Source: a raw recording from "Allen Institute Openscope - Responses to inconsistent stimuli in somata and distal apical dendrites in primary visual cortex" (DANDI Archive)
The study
Head-fixed mice on a running disc were habituated over days to repeating, consistent visual sequences. Inconsistent events were then introduced during two-photon imaging of pyramidal neurons in primary visual cortex, in cell bodies or distal apical dendrites of layer 2/3 or layer 5, over three or more sessions.

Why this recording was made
It is one of many covering these planes and sessions, and was not chosen for what it shows. Awake female, 96 days old, Rbp4-Cre_KL100;Camk2a-tTA;Ai93; layer 5 distal apical dendrites, 20 µm deep. GCaMP6f brightens when calcium rises with activity. Left: fluorescence, fixed contrast. Right: the same field as dF/F against each pixel's median in this clip, black 0% to white +61%, dim pixels damped. Images A, B, C, D then grey, 0.3 s each, repeat every 1.5 s from 0.6 s; an inconsistent image replaces D at 19.5, 21.0 and 22.5 s. Recorded running velocity is 0 throughout; pupil diameter is 0.34-0.45 mm. The clip covers 0-47.58 s in 160 frames, each averaging 9 raw frames (about 0.3 s), so faster changes are blurred. Pixels 1.04 µm; single plane, motion-corrected by the authors, smoothed; no bleaching correction.

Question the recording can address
Does dendritic fluorescence change during the sequences or around the inconsistent images, and if so where and when?

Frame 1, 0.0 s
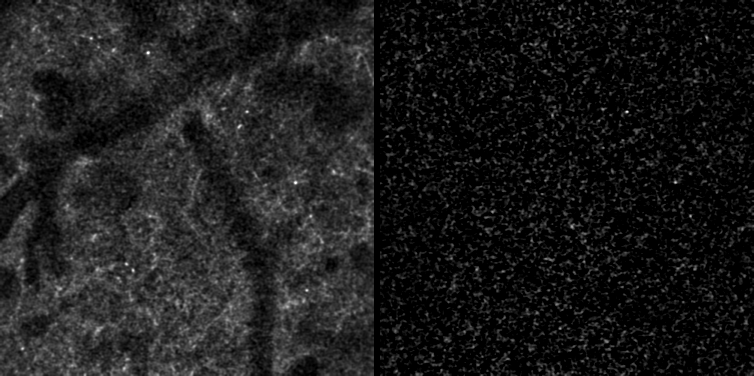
Layer 1 of this mouse's visual cortex is where layer 5 pyramidal neurons spread their apical tufts, and at 20 µm deep the plane slices thin tuft branches while the cell bodies lie hundreds of micrometres below. The GCaMP6f neuropil appears as a fine mesh with short thread-like segments and scattered bright puncta, probably branches crossing the plane, spines or small varicosities. The broad branching dark bands are most likely surface blood vessels, which lack indicator and shade the tissue beneath them.

In other work, tufts receive feedback from higher visual areas and long-range input, while feedforward drive reaches mainly the basal and perisomatic dendrites. Calcium can enter tufts through NMDA receptors, voltage-gated channels during dendritic spikes, or back-propagating action potentials. Tufts are therefore a proposed site for comparing expectation with input, and replacing the expected D image tests whether they signal the mismatch.

At this moment the tufts show no coordinated calcium event. The dF/F map is fine grain spread across the field, consistent with photon noise, and the few brighter points do not line up along a branch. The visible mesh therefore reflects mainly resting indicator fluorescence. Sparse or weak local activity could still be hidden in the noise.

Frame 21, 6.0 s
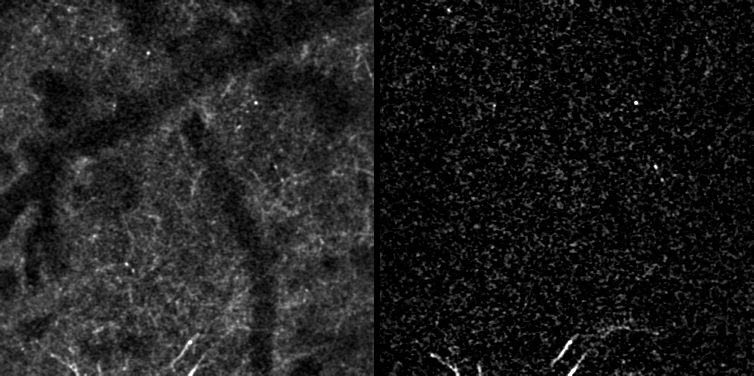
A group of tuft branches has fired a strong calcium event, the first coordinated one so far. Still at rest at 5.4 s, several thread-like dendrites at the lower edge of the field brighten together by 5.7 s and stay bright at 6.0 s, saturating the dF/F scale, while a fainter arching branch rises beside them. The active branches span roughly 250 µm, while neighbouring neuropil stays near baseline, so a focus shift is an unlikely cause. The branches point toward the edge as if they join beyond it, so they probably belong to one layer 5 neuron, or a few. Calcium filling long stretches of several branches fits a dendritic spike or back-propagating burst better than isolated synaptic input, but 0.3 s averaging hides where it began.

The event begins around image C of an expected sequence and lasts into D. In the previous sequences these branches were silent, so the images alone do not reliably drive this response, and spontaneous activity remains possible.

Separately, four puncta scattered over more than 200 µm rise and fall together, first around 3.0-3.9 s and again from 5.7 s. Such coupling between distant beads suggests boutons of one axon, which this layer 5 labelling could include, or beads on one thin dendrite.

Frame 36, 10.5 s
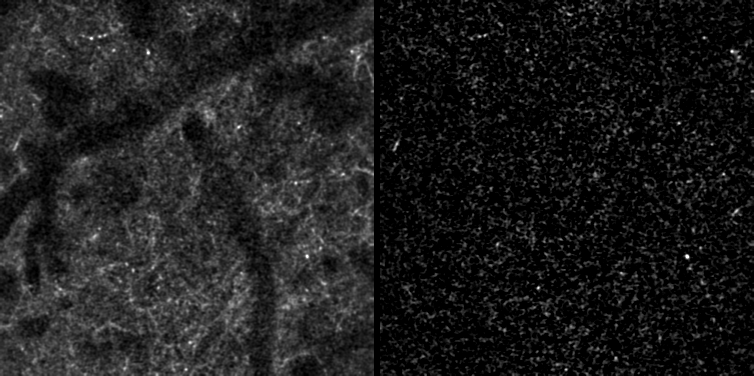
The active tuft branches have returned to rest: by 6.3 s the lower-edge dendrites, saturated at 6.0 s, and their fainter arching neighbour are back in the noise. Such rapid recovery fits a brief calcium entry, probably one short spike burst, with pumps and buffers then clearing the calcium as GCaMP6f unbinds it. The expected C-to-D transition recurs at 7.5, 9.0 and 10.5 s without these branches firing again, which strengthens the case for spontaneous or only occasionally triggered activity.

Otherwise the tufts stay mostly quiet. The four coupled puncta fade by about 6.6 s. A different punctum flickers between 6.9 and 8.4 s, as it did around 0.9-1.5 s, so it is probably a real spine or varicosity that becomes active repeatedly at different sequence phases. At 7.2 s a short segment near the upper margin brightens for a single frame.

At 10.5 s a beaded row, a short segment beside the left vessel and a few sites near the opposite edge brighten weakly. The vessel profiles hold steady, so these are more likely local inputs or sparse activity in different cells than processes carried into the plane.

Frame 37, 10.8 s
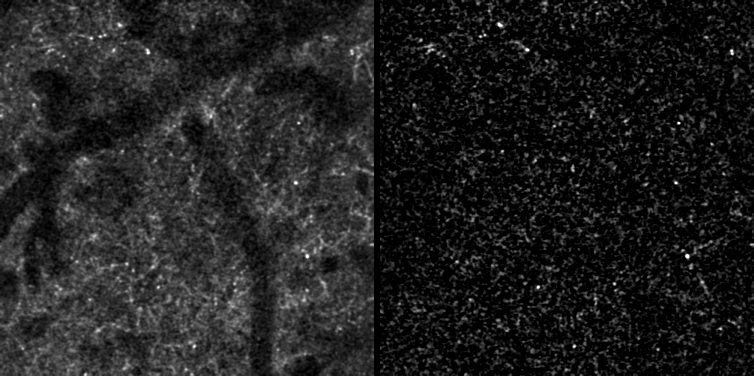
Fluorescence rises faintly across the whole field as expected image D gives way to grey, and a few tuft branches stand out above it. The tissue brightens by about 6% between vessels, to a similar degree in every quarter of the field, so the source is probably broad calcium in many unresolved processes rather than one tuft. The pupil widens over the same seconds, from about 0.37 to 0.42 mm, although the mouse stays still. A rise in arousal that engages layer 1 neuropil is therefore a reasonable guess, though one passage cannot separate that from a visual response or a small change in excitation.

Beside the descending vessel, two thin segments rise faintly on either side of a punctum that was already bright at 10.5 s. Along the upper margin, a short beaded stretch and several puncta also brighten. Because the signal follows short lengths of process, local calcium entry is plausible, perhaps from clustered synaptic input or a weak back-propagating burst. It is far weaker than the saturating event at 6.0 s, whose branches stay silent.

The short segment beside the left vessel fades within one frame, while the site near the upper far edge persists, so these sites do not act as one unit. Vessel profiles keep their width and contrast, so a focus shift is unlikely.

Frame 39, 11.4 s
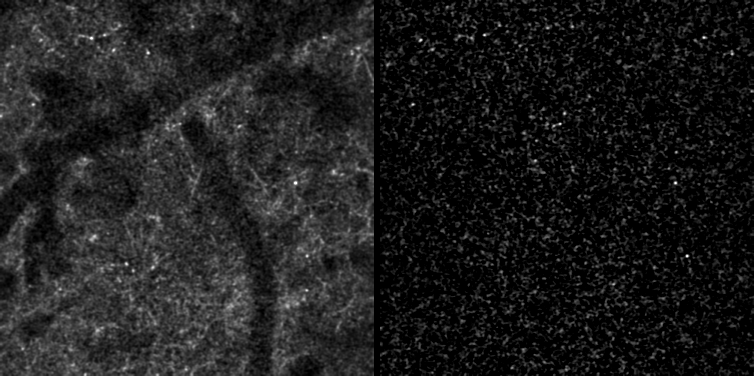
Layer 1 falls back toward rest as the screen passes from grey into image A and on to the A-to-B transition. The field-wide rise drops from about 6% to under 2% by 11.4 s. The two faint segments flanking the persistent punctum beyond the descending vessel are back in the noise by 11.1 s, and most of the beaded signal along the upper margin fades too. The punctum itself weakens and shrinks but lasts through 11.4 s, so that site, perhaps a spine or varicosity, clears more slowly than the adjoining segments or stays active.

The fade of broad signal and local segments together suits calcium clearance after weak activity shared by many processes. By 11.4 s a thin dendrite beside the descending vessel is clearly visible yet shows no dF/F rise, so its brightness is resting indicator rather than activity. The vessels look the same through these frames, which argues against a plane moving away and back. The onset of A brings no coordinated response.

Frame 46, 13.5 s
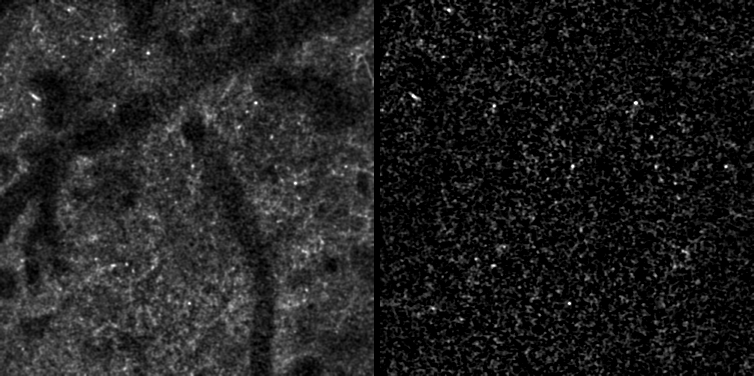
Different tuft branch groups fire one after another, as separate calcium events. A short dendrite beside the left vessel flashes at 12.0 s. By 12.6 s, around grey-to-A of an expected sequence, strong activity appears along the lower edge again, but in largely different branches: crossing processes at the edge, a thin dendrite rising from them and several segments near the descending vessel, spread over about 190 µm. The branches of 6.0 s are almost all dark. In V1 layer 5 neurons, branches of one tuft nearly always share their calcium events [PMC6974354], so this is probably a second neuron, or set of neurons, whose tuft overlaps the first. Its signal drops to about a third by 12.9 s and is gone by 13.2 s.

A third group then lights up around the top of the descending vessel: a bright forked process, a segment on the opposite side and thin branches running up across the large vessel. It lasts through 13.2 s and is gone by 13.5 s. From 12.9 s the four widely spaced puncta that acted together at 3.3 and 6.0 s brighten together once more.

At 13.5 s, during D, the whole tissue brightens by about 6%, as at 10.8 s, while the pupil remains wider than at the start. Another short segment appears within it. Vessel profiles are steady, so broad neuropil activity fits better than a focus shift.

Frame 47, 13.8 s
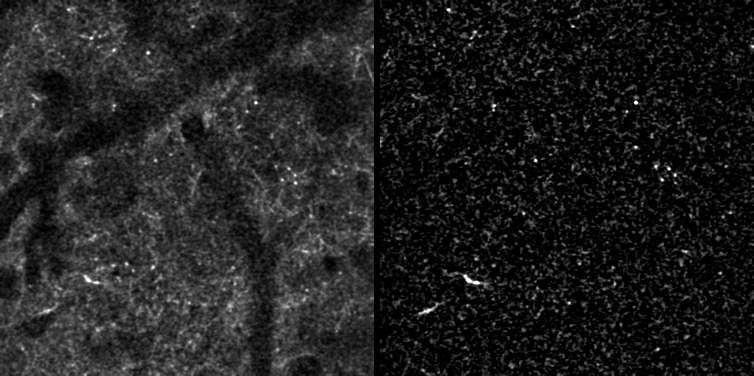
Two short dendritic segments have just become active in the tissue below the left vessel, as expected image D gives way to grey. Both were in the noise at 13.5 s. The brighter one now saturates dF/F along a short core, with fainter tails at both ends, and a weaker segment lies below it at a different angle. Their synchrony could mean two branches of one tuft sharing a dendritic spike or back-propagating burst, but they do not visibly join, so separate cells or local synaptic input remain possible. The tails may mark calcium falling off along the branch, or the branch leaving the plane.

The short segment bright at 13.5 s fades, while the puncta beyond the descending vessel grow brighter together with three distant ones, continuing the shared rise that began at 12.9 s. The field-wide brightening of 13.5 s is still present at about two thirds of its size, and vessel profiles are unchanged, so focus does not explain the new segments. At the same phase at 10.8 s these two segments were not among the active sites, so locking to D or grey is not supported.

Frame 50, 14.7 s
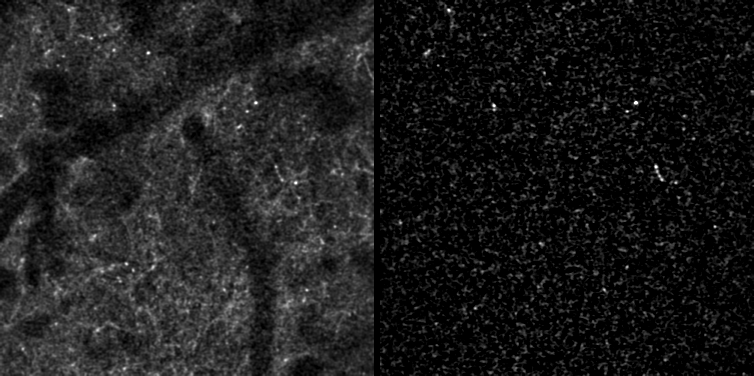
The two dendrites that fired below the left vessel have gone quiet. The lower segment is back in the noise by 14.1 s, while the brighter one leaves only a weak core there and is gone by 14.4 s. Loss within about two frames fits a brief burst of calcium entry followed by extrusion, buffering and GCaMP6f unbinding.

Beyond the descending vessel, the puncta instead remain elevated from grey through A and B, and by 14.7 s, near C onset, some form a short curved row. Three other puncta, two of them on the opposite side of the large vessel and up to about 270 µm from the row, stay bright with it. Beads this far apart sharing one slow time course most likely sit on one thin process, and a beaded layer 5 axon, which this labelling could also include, fits better than scattered spines. Their persistence for some two seconds, against less than one for the dendrites, suggests repeated firing or slow clearance. The tufts show no strong field-wide response to this expected sequence.

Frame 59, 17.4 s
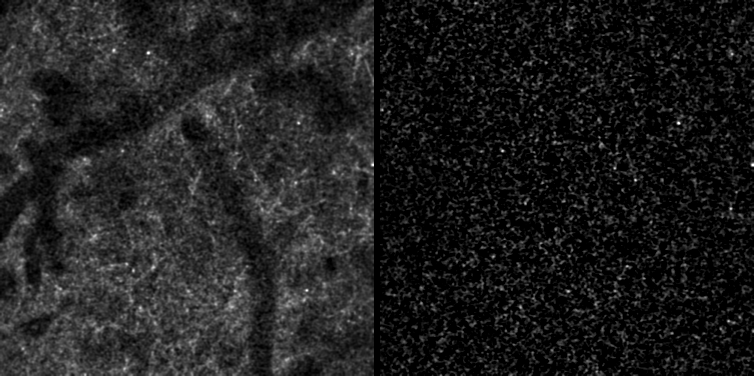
The tufts have gone back to near rest across two more expected sequences, leaving a quiet baseline before the first inconsistent image at 19.5 s. The curved row beyond the descending vessel dims after 15.3 s, is still traceable as a faint continuous line at 15.6 s, and is gone by 16.2 s. Its distant partner puncta fade over the same frames. That shared, gradual fade supports beads on one thin process clearing calcium after repeated activity. A punctum near its end outlasts it and is still faintly visible at 16.5 s.

Two separate puncta below the left vessel, nearly 70 µm apart, brighten together at 15.6 s, vanish by 16.2 s, and return together at 16.8 s. They ignore the first set of puncta, so they probably lie on a different axon or tuft. These times fall near A onset and the D-to-grey transition, so they show no consistent image preference.

At 17.4 s new isolated puncta appear as the tissue as a whole brightens by about 4%. The vessels are unchanged, so this looks like a further weak field-wide rise rather than a change of focus.

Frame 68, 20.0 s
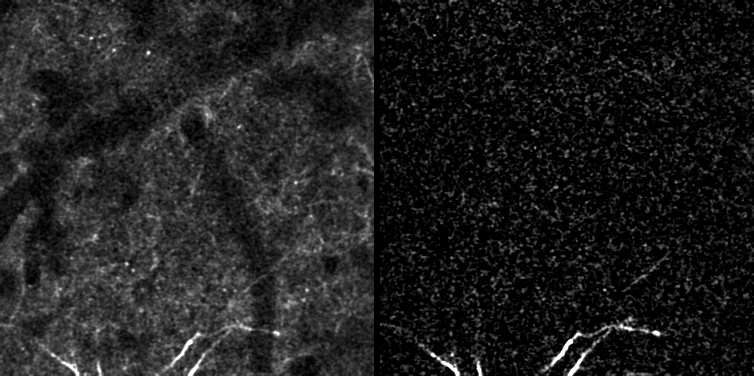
A layer 5 tuft has fired strongly again, this time as the grey after the first inconsistent image (19.5-19.8 s) gives way to A. The lower-edge dendrites, still at baseline at 19.8 s, saturate dF/F by 20.0 s on both sides of the field. Their calcium signal runs along the arching branch and across the descending vessel, and a thin straight process farther up joins weakly. The branches look thickest at the edge and thin away from it, which supports parent dendrites just outside the field and one neuron, or a few, driven by a dendritic spike or back-propagating burst. The layout repeats the 6.0 s event almost exactly, so the same branches are firing a second time, about twice as strongly; the 12.6 s branches stay dark.

The timing suits a mismatch response, but the 6.0 s firing came in an expected sequence. During the inconsistent image itself, at 19.5 s, two thin processes brighten briefly, one at the top of the descending vessel and one below the left vessel. The first was already visible at 19.2 s, so the image did not start it. The tissue also stands about 4-5% above baseline, no more than at expected Ds such as 10.8 and 13.5 s.

Earlier, a short segment near the lower far edge brightened at 18.0 s, and another above the large vessel at 18.3 s. Both had faded by 19.2 s, showing that sparse local events also occur in expected sequences.

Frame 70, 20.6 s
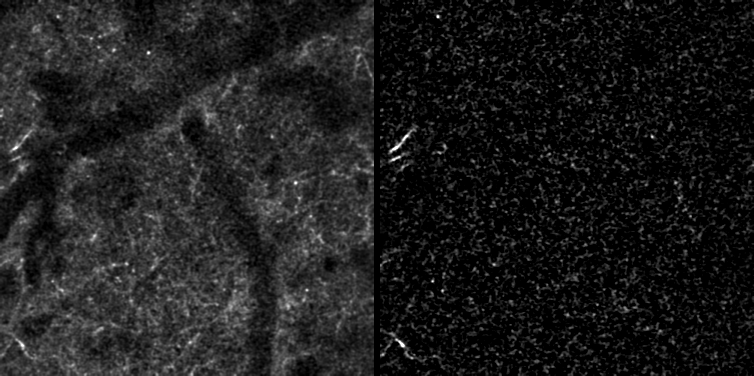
The tuft branches that fired after the first inconsistent image are clearing their calcium, while dendrites elsewhere become active. In the lower-edge group all branches fall together: by 20.3 s the thick edge segments keep roughly 40-50% of their rise and the arching branch about a third, and all are in the noise by 20.6 s. The arch looks faint mainly because it started weaker, so a faster extrusion from thin processes, which have more membrane per volume, is at most a small effect here. Only the faintest side twigs have lost clearly more.

At 20.6 s, around the B-to-C transition, two nearly parallel segments beside the large vessel saturate with a fainter third, and a short dendrite flares in the lower near corner. Both sites were silent at 20.3 s. They lie over 200 µm apart with no visible link, so they could be one wide tuft or separate cells. One of the parallel processes also brightened weakly at 10.5 s, in an expected sequence. The vessels are unchanged, so these are true calcium events.

This activity precedes the second inconsistent image at 21.0 s, so that image cannot have caused it.

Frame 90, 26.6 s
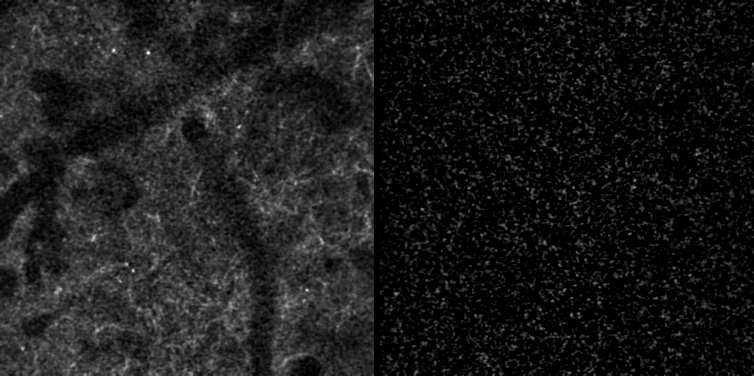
The lower-edge tuft that fired at 6.0 and 20.0 s has fired a third strong event, this time 0.8 s after the third inconsistent image ended. At 23.6 s, around the B-to-C transition of an expected sequence, the same thick segments saturate dF/F and the arching branch lights up across the descending vessel. By 23.9 s about half the signal remains, and by 24.2 s all branches are at rest. The repeating layout supports one neuron's tuft, or a few, driven by a dendritic spike or back-propagating burst.

These branches were silent in the grey after the second inconsistent image (21.5 s) and during the third (22.7 s), when only isolated puncta brightened and the tissue as a whole stayed near baseline. The three events share no sequence phase, and 3.6 s separates the last two against 14 s before, so the tuft keeps no regular rhythm. Mismatch locking looks weaker, although a delayed effect remains possible.

At 25.7 s, during expected D, a compact cluster of puncta flares near the upper far corner beside a faint process, perhaps spines or varicosities with local calcium entry. It is gone by 26.6 s, when the tufts are quiet.

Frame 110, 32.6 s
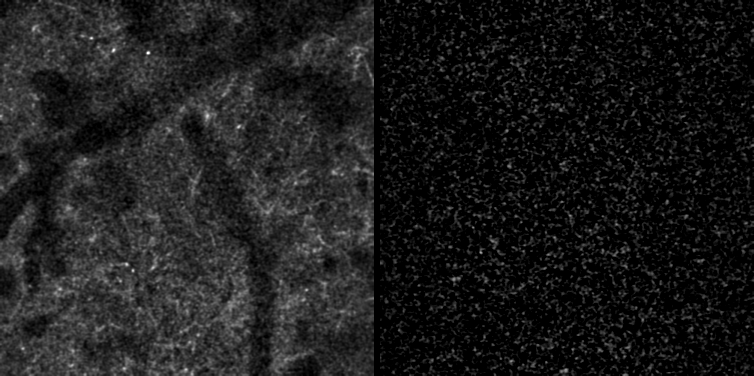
Individual tuft processes fire briefly and separately across expected sequences, then layer 1 settles back to rest. At 27.5 s, around grey-to-A, a short process flares near the left vessel; it is one of the parallel processes that fired at 20.6 s, now active alone, and it is silent by 27.8 s. At 28.7 s, around the end of expected D, a thin dendrite in the tissue between the left and descending vessels has brightened along roughly 60 µm, strongest in its middle, and it stands out in raw fluorescence too. A continuous rise like this suggests calcium entry along one branch, through a local dendritic spike or a back-propagating burst that the plane only partly captures. Scattered puncta brighten with it, but they form no branch.

The dendrite is fading at 29.0 s, back in the noise by 29.6 s and silent when D returns at 31.7 s, so D does not reliably drive it. The lower-edge tufts show no event. At 32.6 s the field is at rest. No lasting rise follows the inconsistent images.

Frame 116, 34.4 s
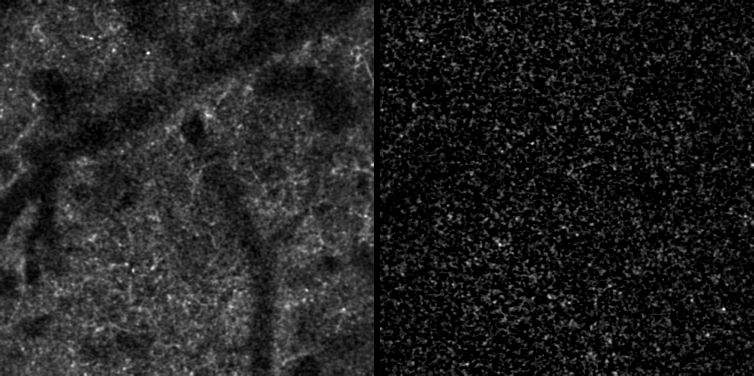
A dendrite between the left and descending vessels fires a brief calcium event around the end of expected D. At baseline at 32.9 s, it brightens strongly along roughly 50 µm at 33.2 s, with a fainter continuation toward the descending vessel, and also stands out in raw fluorescence. A weaker process running away at an angle, two bright puncta toward the left vessel and a faint process at the top of the descending vessel rise in the same frame. They may share one tuft through a dendritic spike or back-propagating burst, but no visible link excludes separate cells.

By 33.5 s only traces remain, and by 33.8 s all are in the noise, which suits a small, single calcium entry. The 28.7 s event arose in the same tissue at a similar phase, but the Ds at 30.2 and 31.7 s brought no such event, so two coincidences do not establish locking.

At 34.4 s, around the C-to-D transition, fluorescence lifts across the whole field by about 7%, the largest such rise so far, with only a faint segment beside the descending vessel standing out. The pupil widens from about 0.35 to 0.44 mm in these seconds while the vessels look unchanged, so arousal-linked activity in the neuropil is a likely cause. The lower-edge tufts stay silent.

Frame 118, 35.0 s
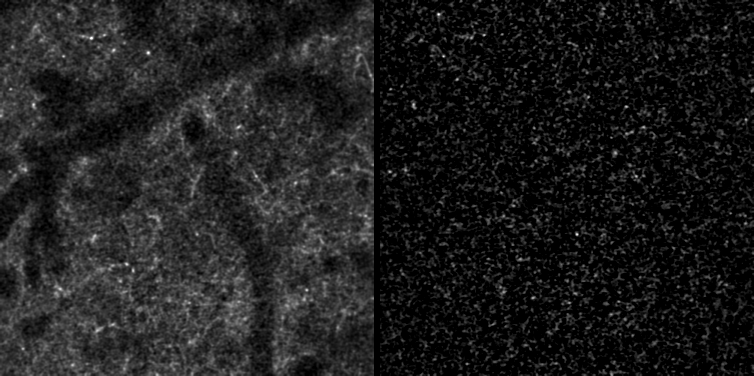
A thin dendrite beside the descending vessel brightens briefly as expected D gives way to grey, on top of the field-wide rise that began at 34.4 s. At 34.7 s it stands out along roughly 40 µm, in raw fluorescence too, with a bright punctum near its upper end and a weak beaded stretch beyond. By 35.0 s the dendrite is back near its baseline and only traces of the punctum and beads remain.

A weak local dendritic spike, or a burst reaching this one branch, could do this. The signal is small, and the dendrite is already visible at rest, so a slight change in how the plane cuts it cannot be excluded. The vessels keep their width and contrast through these frames, however, which makes weak calcium entry the likelier reading.

The broad brightening fades over the same frames, from about 7% at 34.4 s to near baseline at 35.0 s. It resembles the rise at 10.8 s, which also came with a wider pupil and a few faint segments beyond the descending vessel. The faint segment at 34.4 s has vanished, and the lower-edge tufts stay silent.

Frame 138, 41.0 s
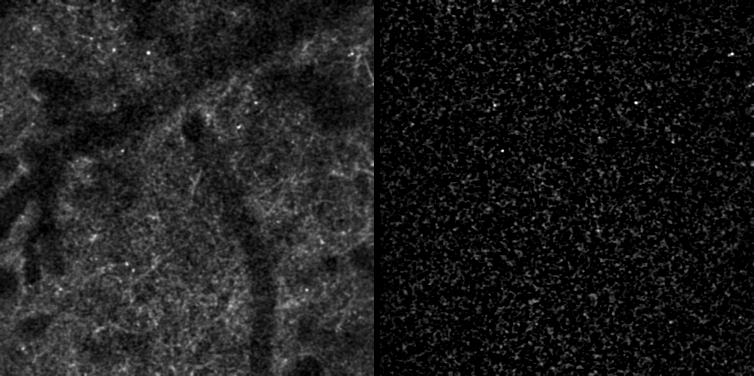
The layer 5 tufts stay near rest through four expected sequences, with no branch-length calcium event at any point between 35.3 and 41.0 s. Neither the lower-edge tufts nor the dendrites that fired at 28.7 and 33.2 s rise above the noise, whichever image is showing.

What remains active is a handful of isolated puncta that recur at fixed sites, so they are real structures such as spines or axonal varicosities, not random photon noise. Two below the left vessel are bright together at 35.6-36.2 s, 37.4-37.7 s and 39.8-40.1 s, although at 38.9 s (C) one is clearly stronger, so they are tightly but not perfectly coupled. The four widely spaced puncta that rose together at 3.3, 6.0 and 13-15 s do so again from about 39.2 to 40.7 s, across several images and the grey.

Puncta that keep the same partners over tens of seconds suggest two thin processes, probably axons with strings of boutons or thin dendrites, each firing in its own slow episodes. Beads merely passing through the plane would not explain partners this far apart, with the vessels steady. Nothing suggests a delayed response to the inconsistent images.

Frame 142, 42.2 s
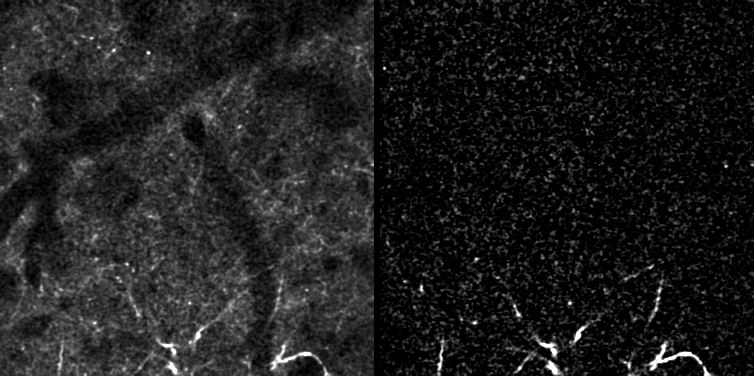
A tuft at the lower edge fires a strong calcium event, ending the long quiet spell. Its branches are at baseline through A, B and C of an expected sequence, then by 42.2 s, around D, thick segments at the edge saturate dF/F. Thinner branches, a hooked dendrite beyond the descending vessel and a process beside that vessel light up with them, and all stand out in raw fluorescence. Active branches span roughly 300 µm within one 0.3 s frame, too fast for calcium diffusion, so electrical spread is likely: a dendritic spike or back-propagating burst.

These are not the branches of 6.0, 20.0 and 23.6 s, which hardly join in, and they share only a few stretches near the descending vessel with those of 12.6 s. Since sibling tuft branches in V1 layer 5 neurons are active together in nearly all events [PMC6974354], probably a third neuron, or set of neurons, is firing here, with a tuft interleaved among the others. The rest of the field stays quiet and the vessels are steady, so a focus shift cannot account for it. The coupled pair of puncta below the left vessel is bright too, but it had begun to brighten at 41.9 s.

This event comes over 19 s after the last inconsistent image, so such images are not required. Only this one firing of these branches is seen, though dozens of Ds passed, so a response to D is unlikely.

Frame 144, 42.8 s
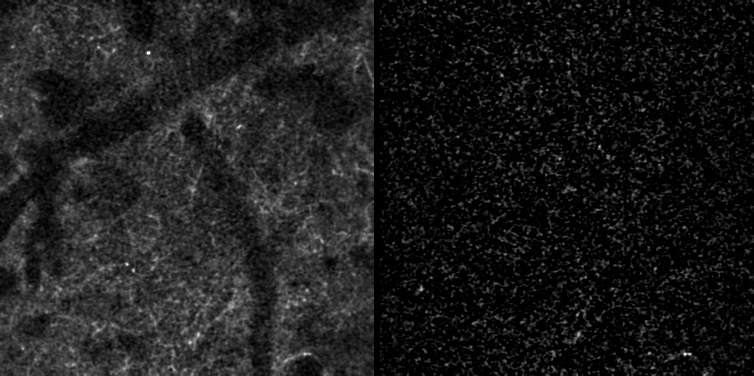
The newly active lower-edge tuft clears its calcium, from its thin branches first. By 42.5 s, in the grey after D, the thick segments and the hooked dendrite beyond the descending vessel still hold some 70-80% of their rise, while the thin upright process toward the near side keeps about a third and other thin branches roughly 40-60%. By 42.8 s, during A, only traces remain on the hooked dendrite and one thick segment.

This suits faster extrusion from thin processes, whose large membrane area for their volume speeds calcium turnover (models in PMC4107854). Yet the order is not a fixed rule: after 20.0 s the arching branch of the other tuft kept nearly the same fraction as its thick neighbours, after 12.6 s all branches fell alike, and at 23.9 s a thin end outlasted some thick ones. Longer firing in the thick parent branches, or signal near the indicator's ceiling there, could look the same. The whole event also decays more slowly than the earlier ones, which hints at a longer burst.

The lack of re-firing in these frames fits one burst. No other branches respond as A begins, though the pair of puncta below the left vessel lingers.

